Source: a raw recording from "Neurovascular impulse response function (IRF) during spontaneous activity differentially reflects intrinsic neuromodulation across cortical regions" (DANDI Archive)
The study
The authors use widefield imaging of dorsal cortex in awake, head-fixed mice to compare spontaneous neuronal calcium, neuromodulator release and haemoglobin changes, while pupil size, whisking and body movement track arousal.

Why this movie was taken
It is one of many resting-state recordings, with no stimulus, and was not chosen for what it shows. Female Thy1-jRGECO1a mouse Thy1_335, with EEG electrodes; windows over both hemispheres, anterior up (the picture may be rotated or mirrored). Left: population neuronal calcium (jRGECO1a). Middle: norepinephrine (GRAB-NE). Right: total haemoglobin, i.e. blood volume, from reflectance (dilating vessels brighten). All panels show the same field as change from each pixel's clip median, so steady levels are invisible: brighter is more, darker less. Black to white: calcium -6.9 to +11.4% dF/F, GRAB ±3.0% dF/F, haemoglobin ±2.0 uM. Excerpt of 54 s, 181 frames, 0.3 s apart; middle and right were sampled every 0.6 s, with alternate frames interpolated. Single cells are not resolved. Fluorescence was corrected for haemoglobin absorption, but vessel artefacts can remain; no added motion or bleaching correction. Recorded pupil was 28-42% of eye diameter, largest at 34-38 s; the largest body movement was at 28-30 s. No scale.

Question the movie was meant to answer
How do spontaneous calcium, norepinephrine and blood volume vary over space and time, and does the coupling between neuronal activity and haemodynamics depend on neuromodulation?

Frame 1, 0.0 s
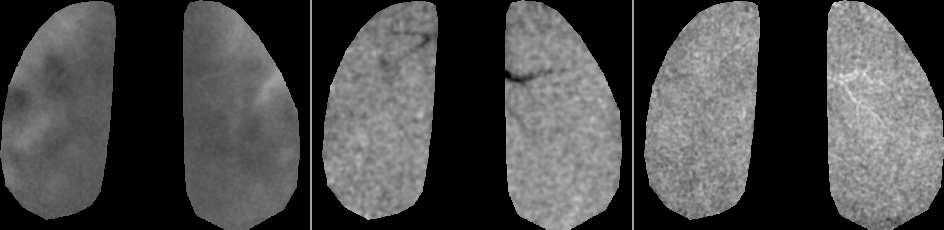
Thy1-expressing neurons, mostly excitatory pyramidal cells, report pooled calcium through jRGECO1a, with spiking and dendritic and axonal activity summed over many cells. Locus coeruleus axons spread through the same cortex, and GRAB-NE follows the norepinephrine they release. Pial arteries and the vessels beneath them set blood volume. Local activity normally dilates arterioles within about a second or two, whereas norepinephrine, known from other work to rise with arousal, can constrict arterioles through alpha-1 and pericytes through alpha-2 receptors [PMC12516802] and also alter neuronal firing. The recording asks how these influences combine without a stimulus.

At this moment the cortex shows local rather than global activity: calcium is near its median over most of both hemispheres, with modestly raised lateral patches and, in one hemisphere, depressed spots beside them. Norepinephrine is close to its median across the tissue, so there is no sign of a broad release event. Parenchymal blood volume is slightly above median, but a branching surface vessel in one hemisphere stands out. Its thick trunk lies at the midline and thins laterally to about a third of that width, so it is probably a pial vein draining toward the sagittal sinus. The dark GRAB-NE branch at the same site is probably residual haemoglobin absorption, not a local loss of norepinephrine. One frame cannot tell whether that vessel is filling or emptying.

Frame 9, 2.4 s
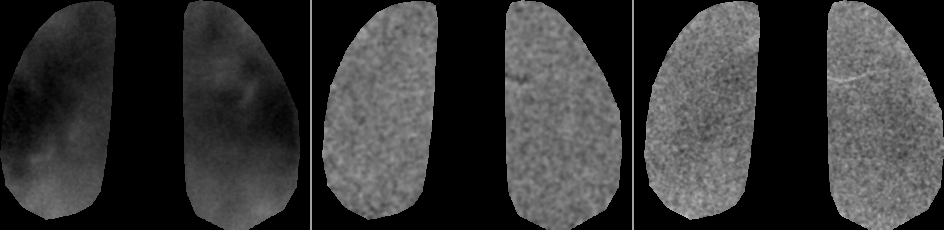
Pyramidal populations are switching between regional active and quiet states in under a second, largely in parallel across hemispheres, as callosal and shared thalamic input would favour. Calcium sank in both central territories, rose in both anterolateral margins, then within one sample collapsed across anterior and lateral cortex, sparing the posterior areas. This resembles the synchronous pauses in firing of quiet wakefulness, although 0.3 s sampling may miss faster cycles.

GRAB-NE brightened briefly near 1.2 s, by about 1%, and is now slightly below median. The rise outlined vessels and vanished within about a second, too fast to read as clear locus coeruleus release. Tissue haemoglobin dipped meanwhile, so incomplete absorption correction may contribute, but the pial trunk was bright in both GRAB-NE and haemoglobin, which absorption alone cannot produce; pulsation or slight brain movement is likelier there.

The pial vessel's haemoglobin signal strengthened at 1.2 s and then largely faded, which could be filling followed by emptying, but the same movement is plausible. Parenchymal blood volume remains mildly low centrally; any vascular response to the newest calcium drop would come later.

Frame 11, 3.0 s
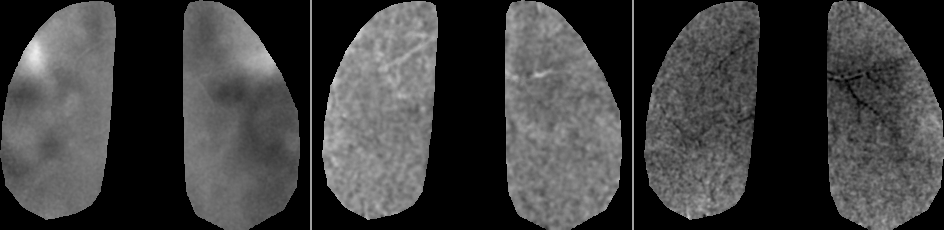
The quiet state broke into a strong, brief, bilateral burst. By 2.7 s, pyramidal populations in the lateral cortex of both hemispheres, probably somatosensory, went from suppressed to near the top of the calcium range, while anteromedial strips rose moderately and anterolateral cortex stayed quiet. At 3.0 s the lateral patches had fallen back and the anterolateral populations were active instead, more strongly in one hemisphere. This fits rebound from a synchronous pause, with activity passing forward through corticocortical connections, but separate thalamic drive to each area would look the same at this sampling.

Blood volume fell across both hemispheres, and pial branches now stand out as low. This is too early to be the dilation expected after the burst. It may be vessel narrowing, though undersampled heartbeat pulsation or slight brain movement could change it this fast. GRAB-NE rose faintly, brightest along vessels as haemoglobin dropped, so incomplete absorption correction again explains it better than clear norepinephrine release.

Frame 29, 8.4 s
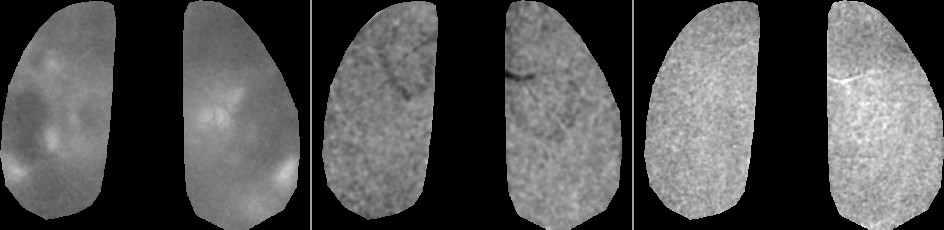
Pyramidal populations keep cycling between regional bursts and pauses, with anterolateral and medial territories well matched across hemispheres and lateral cortex less so. Anterolateral neurons burst first in one hemisphere at 4.5 s, then in the other at 4.8 s. Lateral patches were active on both sides at 6.0 s, unequally. By 6.6 s calcium had fallen deeply across central cortex on one side while posterior populations in the opposite hemisphere were raised, but at 6.9 s both anterolateral territories went deeply silent together, and 0.3 s later central cortex on both sides rebounded. Weaker central and posterolateral patches persist at 8.4 s. Callosal coupling is known to be strong in quiet wakefulness [PMC8253780] and could align these swings, with local recurrent circuits probably explaining the one-sided ones.

Blood volume is broadly high at 8.4 s, along with the transverse pial vessel, but it has swung repeatedly since 3.0 s, so this sample alone does not establish neurovascular dilation. The recurring swings weaken my earlier suggestion of vessel narrowing and favour undersampled pulsation, breathing or movement. GRAB-NE inverts haemoglobin mainly along vessels, suggesting residual absorption there. In tissue it dipped at 4.2 and 6.0 s without a matching blood-volume rise, so its brief swings are not simple mirroring either; no clear norepinephrine release is evident.

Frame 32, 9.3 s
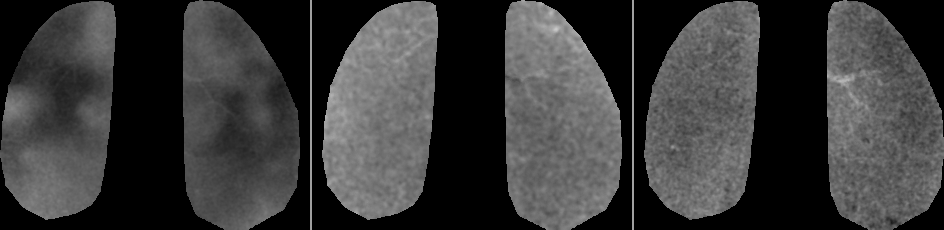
Pyramidal populations passed from scattered patches through a one-sided burst into another pause, all within 0.9 s. Posterolateral patches faded first on both sides, while the central patch in one hemisphere lasted until 8.7 s and was below its surroundings by 9.0 s. Lateral neurons in the other hemisphere then peaked, and by 9.3 s calcium had dropped across central and anterolateral cortex on both sides. The posterior cortex was relatively spared on the burst side, where small lateral and medial patches also persisted. The bilateral pause again suggests shared callosal or thalamic input, whereas the preceding burst looks locally generated.

Blood volume fell steadily across the tissue, yet the transverse pial vessel and its branches stayed high. That separation could be a vein still carrying blood away after the tissue has emptied, although slight brain movement could mimic it. GRAB-NE stayed near its median overall, edging up anteriorly and down posteriorly as haemoglobin fell everywhere, and an anterior vessel flipped from dark to bright. Nothing here indicates norepinephrine release.

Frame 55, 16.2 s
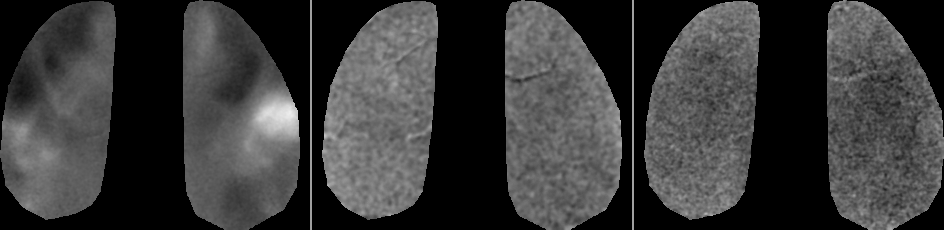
Pyramidal populations alternated paired and one-sided bursts and have now entered a strong regional burst. At 11.1 s lateral neurons burst on both sides, more strongly in one hemisphere, and activity passed to paired medial territories by 11.4 to 11.7 s, though vessels bright in the calcium signal at 11.4 s mean part of that broad rise is artefact. Lateral activity returned at 12.3 s on both sides, and callosal or shared thalamic drive would fit these pairings. From 15.9 s the lateral cortex of one hemisphere, probably somatosensory, has burst largely alone, and at 16.2 s it nears the top of the calcium range. Anterolateral populations in both hemispheres are quiet, so excitation and pause coexist in neighbouring areas.

Blood volume dipped sharply at 11.4 s, peaked near 12.6 s and is now low, too early to reflect the newest burst. The pial trunk, probably a vein, went from high to strongly low at 11.4 s and back to high by 12.0 s; reversal this fast favours pulsation or movement over a change in calibre.

GRAB-NE was high at 10.2 and 13.8 s but low at 12.6 s. Its vessel signal still inverts haemoglobin, but tissue GRAB-NE was high at 13.8 s with blood volume at its median, so absorption does not explain everything. Brief norepinephrine release is possible; such rapid reversals still favour artefact.

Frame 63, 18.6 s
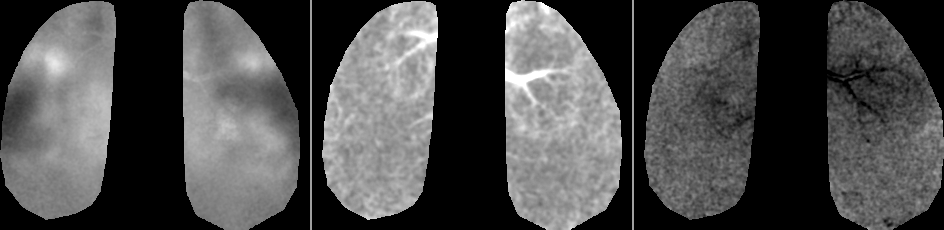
Pyramidal populations came out of another paired pause into broad activity, while the anterior surface vessels lost blood volume. The lateral burst ended by 16.5 s. A matched central pause followed at 17.4 s, then anterolateral patches were active on both sides at 18.3 s. Calcium is now raised across medial and posterior cortex, although lateral neurons remain quiet. This bilateral matching again favours callosal or shared thalamic drive.

Blood volume was high at 17.4 s and is now low, most strongly along the pial branches. Paired dark margins around a paler core suggest a vessel narrowing from both sides, whereas simple sideways movement should darken one edge and brighten the other. That revives vessel narrowing, though pulsation or focus shifts could contribute. The lateral burst site is less depleted, but it already was at 16.2 s, so this is weak evidence for local dilation.

GRAB-NE swung from low to broadly high. Norepinephrine release with adrenergic constriction would fit, but the inverted vessel pattern keeps residual absorption likely; a sustained tissue rise would favour release.

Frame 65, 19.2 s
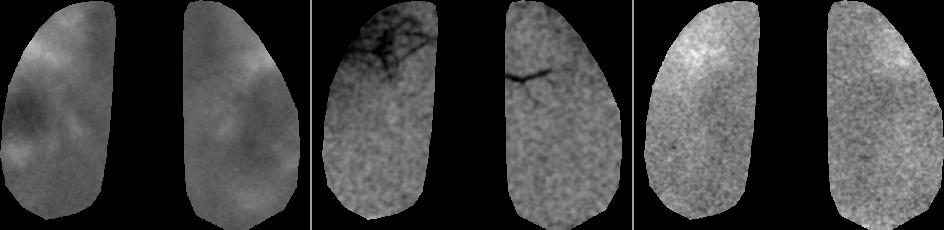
The anterior cortex now shows this clip's best candidate for neurovascular coupling so far. Pyramidal populations in paired anterolateral patches were active at 18.3 to 18.6 s, and by 19.2 s blood volume is raised over nearly the same places, strongly in one hemisphere and weakly in the other. The roughly 0.6 to 0.9 s lag and faint branching pattern fit early arteriolar dilation. One sample cannot prove it, since a tissue-wide rebound in blood volume is superimposed.

Meanwhile, calcium fell across medial and posterior cortex. Lateral neurons in one hemisphere remain quiet, while weaker bilateral anterolateral activity persists.

GRAB-NE lost its broad rise within 0.6 s and turned dark in the anterior region where blood volume rose most, as residual haemoglobin absorption predicts. The pial branches also returned almost to median. This weakens my suggestion of norepinephrine-driven constriction at 18.6 s; rapid pulsation or movement is likelier.

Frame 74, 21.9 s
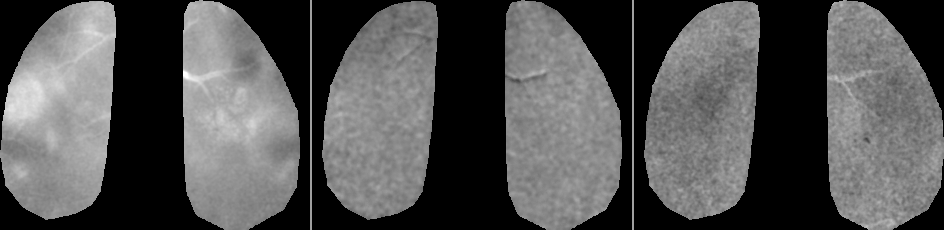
Pyramidal populations moved from local bursts into a pause and then an apparent broad rebound. A central patch in one hemisphere became active at 20.4 s and stronger at 21.0 s, alongside posterolateral activity. By 21.6 s calcium had collapsed across central cortex in the opposite hemisphere and lateral cortex on the patch side, sparing anterolateral margins. Within 0.3 s, lateral neurons on the paused side formed a discrete active patch, probably through recurrent rebound or thalamic drive. Calcium rose over the rest of both hemispheres too, but pial vessels were at their brightest in the calcium signal in this frame, so movement or imperfect correction probably inflated that broad part.

The anterior blood-volume rise faded by about 20.4 to 21.0 s in the hemisphere where it had been stronger and outlasted it slightly in the other, still relatively high at 21.0 s. A response of about two seconds on both sides supports local dilation after the earlier anterolateral burst. The transverse pial vessel stayed high from 19.8 s, perhaps from continued drainage, though shift or focus change could also sustain it.

GRAB-NE surged along vessels at 20.4 s and reversed by 21.0 s while haemoglobin there remained high. Simple inverse mirroring therefore fails; correction mismatch or movement is likelier than norepinephrine release.

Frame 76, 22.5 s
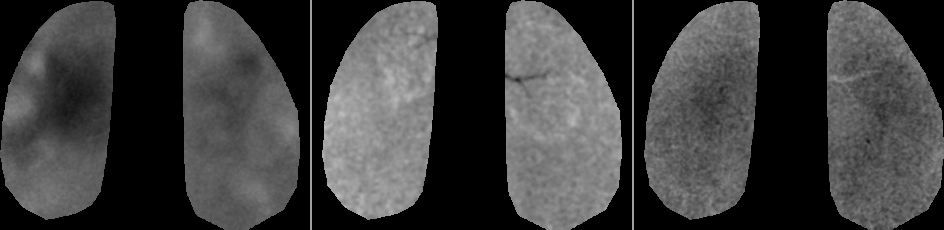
Pyramidal populations have dropped back into a deep pause in the central cortex of the hemisphere that had just burst. The lateral burst had largely faded by 22.2 s, and by 22.5 s central calcium is far below median, while small lateral and anterolateral patches stay active at its edge. The opposite hemisphere pauses more weakly. A second central pause within about 0.9 s on the same side suggests local recurrent circuits cycling between active and silent states, though a focal loss of thalamic drive would look similar.

Central blood volume was already low before this pause, so this pause cannot have caused it; reduced vascular drive from the 21.6 s pause is possible. GRAB-NE rises slightly in tissue and along faint looping lines over central cortex, probably pial arteries, where less haemoglobin would absorb less light, but it darkens along the presumed vein as haemoglobin signal there weakens. Norepinephrine release therefore remains unproven, especially as 22.5 s is interpolated.

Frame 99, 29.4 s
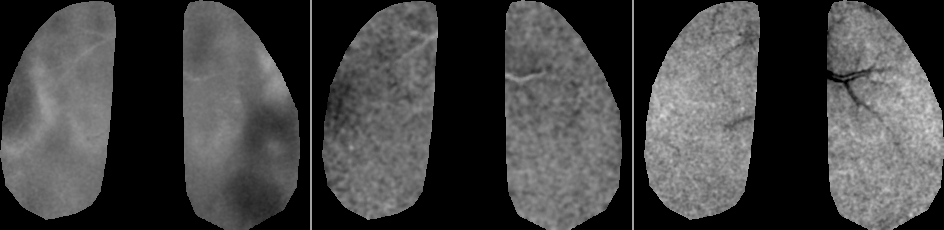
Pyramidal populations kept alternating between pause and burst, with two strong paired bursts before flattening as the animal moved. The pause deepened across one hemisphere and both anterolateral territories by 23.4 s, then central activity returned at 23.7 s. Anterolateral neurons fell silent again on both sides at 24.9 and 25.5 s while lateral patches were active, and at 25.8 s the same anterolateral territories saturated the calcium range, which shared callosal or thalamic input would fit. Lateral neurons burst in one hemisphere from 26.7 s, and at 27.6 s the opposite lateral cortex joined and overtook them, again saturating. At 29.4 s calcium is mostly moderate, with lateral pauses persisting and reaching posterior cortex in one hemisphere.

Local hyperaemia followed both bursts. Anterior blood volume rose on both sides by 26.4 s, about 0.6 s after the first, and both lateral cortices stood about 0.4 uM above the field average from 28.2 to 29.4 s, 0.6 to 1.8 s after the second. This strengthens the case for neurovascular dilation.

At 29.4 s the presumed pial vein has abruptly lost haemoglobin while tissue stays slightly high. In other awake mice, large draining veins lose haemoglobin quickly at locomotion onset [PMC11931294], so the recorded movement could drive this, though focus or shift could too. GRAB-NE shows no tissue-wide rise now to support norepinephrine-driven constriction.

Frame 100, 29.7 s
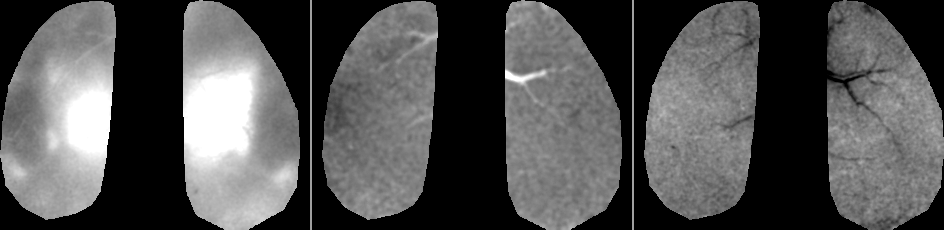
Pyramidal populations in medial central cortex have fired a massive paired burst, probably in the limb and trunk sensorimotor areas. Within 0.3 s, calcium there went from moderate to beyond the top of the range on both sides, over a larger area in one hemisphere. The burst falls within the largest recorded body movement, so motor drive and sensory feedback are both plausible; this sampling cannot order them. Posterior calcium also rose, ending the one-sided posterior pause, and paired posterolateral patches lit up, while lateral cortex stayed relatively low. The flattening at 29.4 s was therefore only a brief lull.

Neither GRAB-NE nor haemoglobin shows a matching patch, which argues against movement artefact as the burst's main source. Tissue blood volume fell and more pial branches darkened, too early to be a response to this burst. GRAB-NE rose slightly in tissue but mostly along those vessels, so constriction with norepinephrine release remains possible, but movement or residual absorption is likelier, especially as both panels are probably interpolated here.

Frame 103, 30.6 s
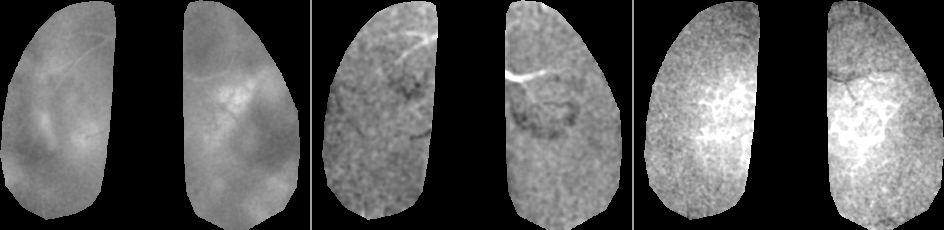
Arterioles are now delivering functional hyperaemia to the territory that just burst, the clearest neurovascular coupling so far. The paired sensorimotor burst spread on the side that started smaller, peaking there at 30.0 s while already shrinking on the other, then collapsed by 30.3 to 30.6 s. Posterolateral populations peaked slightly later, and one lateral cortex remains quiet. Blood volume was still low at 30.0 s, but by 30.6 s it averaged about 1.7 uM above median over both medial territories, roughly a second after burst onset. A looping, branched network rose most, as expected of dilating pial arteries, but 30.3 s is interpolated, so it cannot show that they led the tissue.

The transverse vessel and its diagonal branch, probably veins draining to the sinus, stay low while this network fills. They dropped by 29.4 s, before any hyperaemia, so they are not simply responding to it. Other work describes the same order at locomotion onset, an early loss of haemoglobin in draining veins and then cortical filling, and suggests it makes space for the incoming blood [PMC11931294]; movement or focus change could still mimic it.

GRAB-NE shows no broad rise; its dark arcs inside the hyperaemic territories suggest residual absorption rather than local norepinephrine loss.

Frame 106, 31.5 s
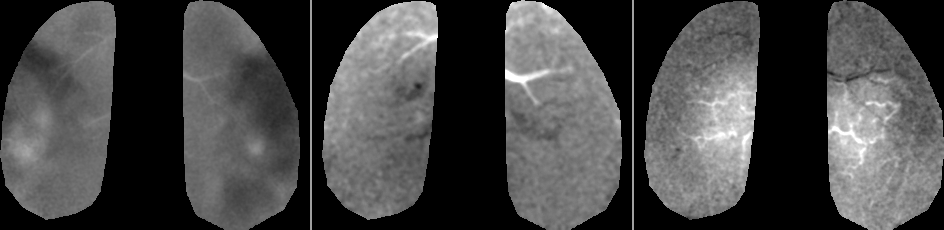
Pial arteries probably remain dilated after the sensorimotor burst, although the neurons that triggered it have returned to near their median calcium. The looping branches over both medial territories stay high through 31.5 s while the surrounding tissue's blood volume recedes, so they stand out more sharply. Continued supply after the burst fits arteriolar dilation outlasting activity, while a tissue-wide fall is superimposed, clearest anteriorly. The presumed veins remain low; movement, focus or passive narrowing could explain this.

Pyramidal populations are cycling locally again. Anterolateral neurons in one hemisphere were deeply paused at 30.9 s and partly active by 31.2 s, as the pause shifted toward central cortex. By 31.5 s the opposite lateral cortex is deeply quiet, yet small posterolateral patches are active on both sides, suggesting shared drive alongside local pauses.

GRAB-NE has been modestly raised in anterior cortex since 30.0 s, including between vessels, while it slips below median posteriorly. This could be norepinephrine release after movement, but the raised area is where blood volume is falling and the lowered area is where it stays high, so residual absorption remains the simpler reading.

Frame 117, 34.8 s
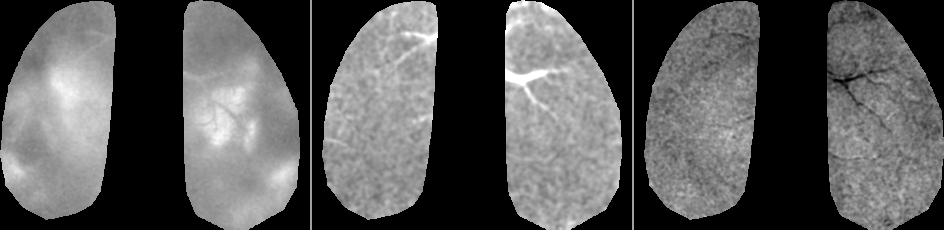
Pyramidal populations climbed out of a deep paired pause into a broad sensorimotor burst. At 32.1 s anterolateral neurons were silent on both sides; at 32.4 s both lateral cortices, probably somatosensory, burst strongly together while anterolateral neurons stayed low. Small patches at their outer margins fired at 32.7 s, followed by paired posterolateral patches at 33.0 s. Medial central populations rose at 33.6 s, eased at 34.2 s, then returned more strongly and peaked at 34.8 s, with posterolateral patches again, suggesting recurring shared thalamic or callosal drive.

The post-movement hyperaemia over medial cortex had largely faded by 32.4 to 33.0 s, so that dilation lasted roughly two seconds. Tissue blood volume is now back near its median, slightly low anteriorly, and the presumed veins remain clearly low; the new burst is too recent to have caused either.

GRAB-NE dipped tissue-wide at 33.6 s, then rose across both hemispheres by 34.2 s, reaching about 0.9% above median at 34.8 s. Norepinephrine release is more credible here, since the rise coincides with the recorded pupil maximum and began while tissue blood volume was still above median, which residual absorption alone would not give. Bright GRAB-NE along low veins still indicates absorption there, and 0.6 s is short evidence.

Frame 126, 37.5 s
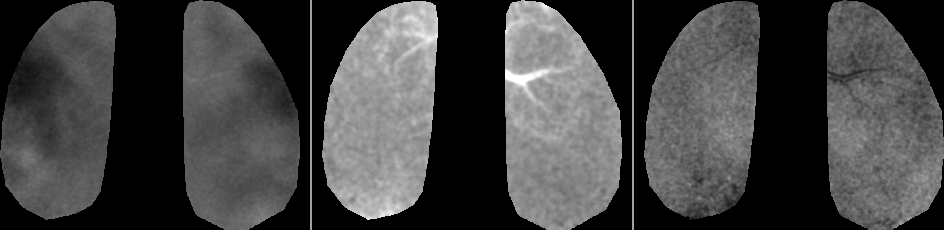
Pyramidal populations let the medial sensorimotor burst fade and have now entered a paired pause, while the burst's vascular response rose and subsided. The burst eased by 36.0 s, but medial and anterolateral activity returned at 36.3 s, in part inflated by vessels bright in calcium. Paired anterior patches persisted at 36.9 s and one lateral cortex was active at 37.2 s, before anterolateral and lateral neurons fell quiet on both sides, more deeply on one, at 37.5 s. Shared thalamic or callosal withdrawal would fit.

Blood volume rose from 35.4 s over medial and posterior cortex and was high through 36.0 to 36.6 s, roughly 1.2 to 1.8 s after the burst. That supports neurovascular dilation, though its spread beyond the burst suggests an added global swing. It fell by 37.2 s, before the pause, which therefore cannot have caused the drop.

GRAB-NE has stayed above its median at every sample since 34.2 s, a plateau of about 0.4 to 0.9% over three seconds that spans the pupil maximum. It was raised together with blood volume at 36.0 to 36.6 s, so tissue absorption alone cannot explain it. This is the clip's best candidate for norepinephrine release; cortical noradrenergic axons are known to lead pupil dilation by about a second [PMC5105162]. It remains unproven, since posterior GRAB-NE is brightest where blood volume is lowest and slow artefacts could be this large.

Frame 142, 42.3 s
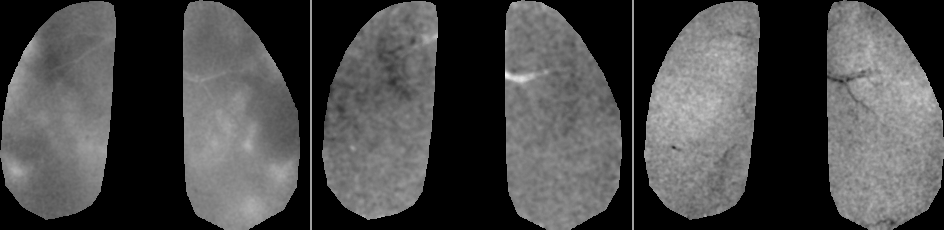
Lateral pyramidal populations, probably somatosensory, went through repeated bursts after the pause, one-sided and then paired. At 38.4 s one lateral patch fired strongly and its partner weakly, while posterior cortex on the stronger side was deeply quiet. The partner side was broadly active by 39.9 s, as central cortex opposite paused, and at 40.8 s both lateral cortices burst together. One side fired alone at 41.4 s, then both burst again at 41.7 s while anterolateral neurons fell quiet, and the other side outlasted it at 42.0 s. Shared thalamic or callosal input could realign these local cycles. By 42.3 s lateral calcium is back near median, with paired posterolateral patches and a medial-posterior rise.

Blood volume was low at 40.8 s and has risen since 42.0 s, including over both lateral cortices, relatively most on the side that fired last. That fits arteriolar dilation after the 41.7 s burst, but the rise is much wider than the bursts.

GRAB-NE stayed high through 38.4 s, when the presumed veins no longer showed bright, so its plateau lasted over four seconds across the pupil maximum. It then alternated, with high samples at 39.6 and 40.2 s, and is now below median as the pupil has narrowed. Norepinephrine release fits this course. Tissue GRAB-NE and blood volume were both low at 40.8 s, so absorption alone cannot explain it, but such fast reversals point to pulsation or movement as well.

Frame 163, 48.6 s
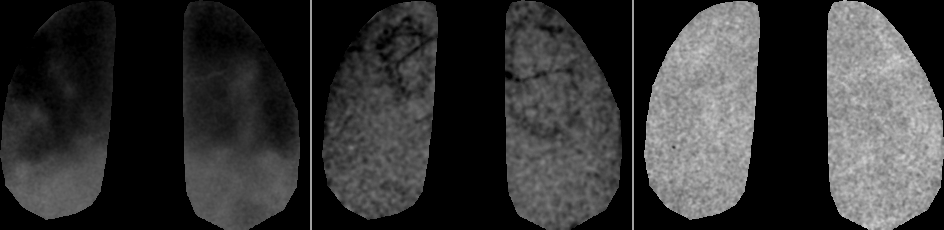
Pyramidal populations have fallen into the clip's broadest deep pause so far, with calcium more than 4% below median over about 56% of the imaged cortex. Anterior, central and lateral cortex are silent in both hemispheres, yet posterior cortex, probably visual and retrosplenial, is spared behind a sharp paired border. Nearly uniform blood volume cannot explain that border, so synchronous silence through shared thalamic or callosal withdrawal is likelier. Before it, anterolateral neurons in one hemisphere burst from 42.9 to 43.5 s, joined by lateral cortex on both sides at the end. Anterolateral populations fired again at 45.3 s, went silent on both sides by 46.8 s, and within 0.3 s burst together at 47.1 s along with lateral cortex, most strongly on one side.

Anterior blood volume was already high at 42.6 s, so the first burst cannot be credited with it. Local rises fit better later: in one anterolateral territory at 46.2 s, 0.9 s after the 45.3 s activity, and over the more active lateral side at 48.0 s, 0.9 s after the 47.1 s burst. The presumed vein flipped from low to high at 43.8 s; so abrupt a change suggests shift or focus.

GRAB-NE was high only posteriorly at 44.4 and 45.6 s, dipped tissue-wide at 46.8 s and is low again now. Falling norepinephrine could favour pauses, but blood volume is high and vessels are dark in GRAB-NE, so residual absorption remains likely.

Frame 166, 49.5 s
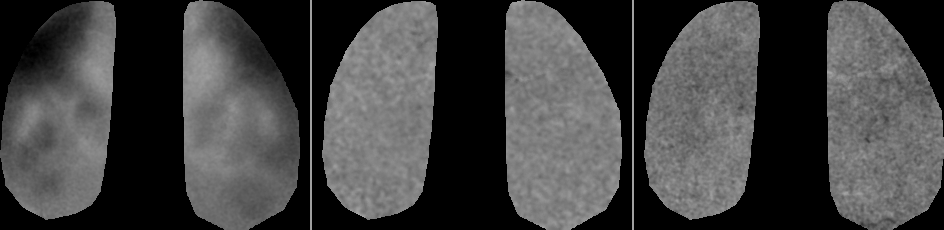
Pyramidal populations flip between silence and activity at every sample, a slow synchronous rhythm like the delta-range cycling described in quiet wakefulness, though 0.3 s sampling is too coarse to give its true rate. The pause at 48.6 s broke by 48.9 s, with an anterolateral patch active in one hemisphere and the lateral margin raised in the other. By 49.2 s central cortex on both sides was deeply silent again, over a larger area on the side of that patch, while posterior cortex stayed spared. At 49.5 s paired anteromedial strips are active and anterolateral neurons remain quiet on both sides. This matching favours shared thalamic or callosal timing, with local circuits setting each pause's extent.

GRAB-NE returned to near median by 49.2 s even as central silence deepened, weakening my suggestion that falling norepinephrine favoured these pauses. Blood volume fell almost uniformly meanwhile, and GRAB-NE vessels flipped from dark to bright, so residual absorption or movement explains that rise better than release.

